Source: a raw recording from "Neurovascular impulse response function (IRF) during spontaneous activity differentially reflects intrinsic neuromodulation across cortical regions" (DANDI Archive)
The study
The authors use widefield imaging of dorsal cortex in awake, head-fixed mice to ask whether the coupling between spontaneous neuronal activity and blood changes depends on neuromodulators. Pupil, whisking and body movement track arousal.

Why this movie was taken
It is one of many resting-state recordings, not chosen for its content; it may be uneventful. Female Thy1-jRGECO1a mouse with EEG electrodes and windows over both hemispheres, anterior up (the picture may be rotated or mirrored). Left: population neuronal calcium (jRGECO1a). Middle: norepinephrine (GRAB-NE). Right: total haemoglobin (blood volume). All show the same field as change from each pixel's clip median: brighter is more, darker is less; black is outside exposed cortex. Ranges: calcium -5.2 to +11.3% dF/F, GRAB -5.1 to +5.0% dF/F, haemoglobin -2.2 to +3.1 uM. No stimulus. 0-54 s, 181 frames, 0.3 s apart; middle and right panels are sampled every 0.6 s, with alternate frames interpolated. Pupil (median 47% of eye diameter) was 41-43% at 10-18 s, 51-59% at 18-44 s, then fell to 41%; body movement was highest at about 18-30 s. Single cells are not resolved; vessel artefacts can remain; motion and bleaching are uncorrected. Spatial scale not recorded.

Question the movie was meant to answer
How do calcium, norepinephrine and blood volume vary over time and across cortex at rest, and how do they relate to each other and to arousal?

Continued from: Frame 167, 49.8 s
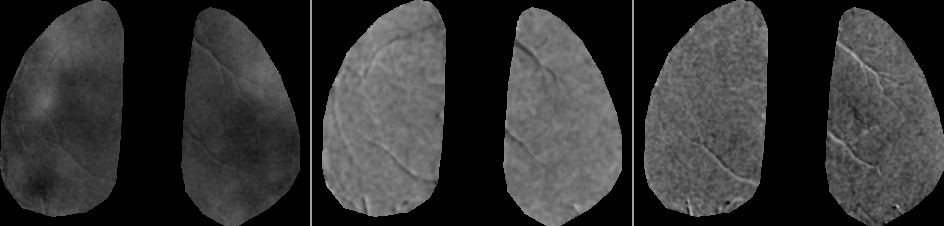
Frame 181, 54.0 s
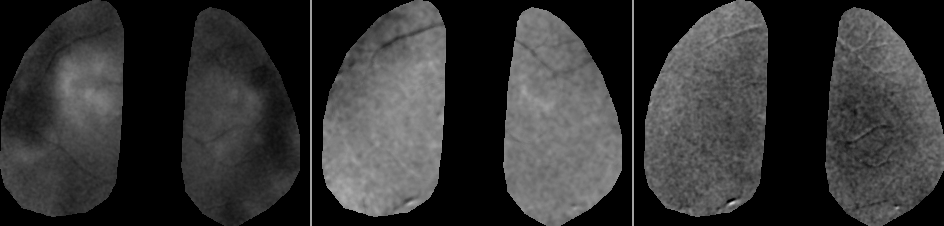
Excitatory activity jumps from anterolateral to medial cortex, ending the clip with a modest, mostly one-sided medial rise at small pupil size. A strong posterolateral focus appears in one hemisphere at 50.1 s, and foci are present by 51.9 s in mid-lateral cortex of one hemisphere and anterolateral cortex of the other. Anterolateral populations on both sides are active by 53.4 s, while mid-cortex is low. At 53.7 s a lateral focus survives on one side; by 54.0 s it falls silent and medial-anterior neurons there reach nearly 3% above their median, about a quarter of the 17.7 s peak, while the other side barely reaches its median. Blood changes too little and too evenly to create this pattern. Reciprocal sensorimotor switching therefore probably does not need high arousal, though vessel-edge relief at 51.9-52.5 s allows a small movement beforehand.

Blood volume dips at 50.4 s, most in one hemisphere, recovers by 51.0 s and sits slightly below its median at the end. The clip stops too soon to test for dilation after the rise.

GRAB-NE flares at 50.4 s with the anterior rings and is back near baseline by 51.0 s, again unlike ordinary norepinephrine clearance. Its final medial-high, anterolateral-low gradient resembles calcium, but the far stronger medial bursts at 24.0-24.6 s produced no such match, so signal crosstalk is unlikely.

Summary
Excitatory neurons in dorsal cortex draw on a blood supply set by arterial tone; arousal and norepinephrine can modify both. From 0 to 16 s, with the pupil moderate then small, neurons made brief lateral foci, some bilateral, without matching swelling. Blood volume and GRAB-NE swung oppositely, probably a body rhythm or leftover absorption rather than norepinephrine release. Calcium climbed from 16.8 s and at 17.7 s medial cortex of both hemispheres fired strongly as body movement and pupil size increased. Pial arteries, judged by their branching, began filling by about 18.0 s, peaked near 20 s and narrowed while activity continued. Further medial bouts preceded filling at 26.4, 30.0 and 37.2 s. At 33.6 s blood rose diffusely through arteries, tissue and veins, including quiet medial cortex, more like a systemic change. Activity weakened after 38 s, before the pupil constricted, and blood volume sank towards its median. Local foci then predominated, ending with a modest medial rise at 54.0 s, too late to test for dilation.

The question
Partly. Calcium varies fastest and most locally, changing within 0.3-0.6 s; blood volume is broader and usually peaks 1-2 s after strong medial bouts (17.7 to about 20 s, 24.6 to 26.4 s, 36.0 to 37.2-37.8 s). Weak foci evoke no clear local response, and 33.6 s shows filling beyond the active sites. Over the clip, mean calcium follows body movement (r about 0.8) and blood volume follows pupil size (r about 0.7). Norepinephrine is not resolved. GRAB-NE mirrors blood with no sign of leading it (r -0.6 in the same 0.6 s sample), and darkens along vessels, so absorption or another optical effect probably dominates its fast swings. Two facts prevent a purely optical reading: a mutant-sensor recording from the dataset shows no such mirror despite larger blood swings, and at matched blood volume GRAB-NE is nearly 3% higher at 21-33 s, mostly during movement, than at 34-41 s. The slow difference could be norepinephrine, but the pupil stays large across it, so drift remains possible. One recording cannot show whether norepinephrine changes coupling.

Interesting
First, blood volume in one hemisphere swings about 1.6 times as far as in the other, in rises and dips alike (10.2, 26.4, 33.6 s), although calcium is similar or slightly weaker there. This looks like a fixed gain, from vascular reactivity, arterial supply or window optics, rather than stronger drive. The ratio is clear, its cause uncertain; unilateral whisker stimulation on each side and a carbon dioxide challenge would compare evoked and activity-independent dilation.

Second, activity jumped from anterolateral to medial cortex within 0.3-0.6 s at 36.0 s, as movement resumed with the pupil large, and more weakly, mostly on one side, at 54.0 s with it small. Sensorimotor networks may inhibit each other or share a travelling thalamic drive. I am fairly confident of the switch, not the mechanism; longer recordings could test recurrence, and silencing one region or its thalamic input could test cause.

Third, arteries narrowed from 21.0 to 23.7 s despite high calcium, while GRAB-NE rose above its median with blood volume still raised. Dilator signals may adapt, or norepinephrine may constrict. The narrowing is clear, but either cause is a guess; adrenergic blockade or locus coeruleus silencing, with two-photon artery diameter, would separate them.

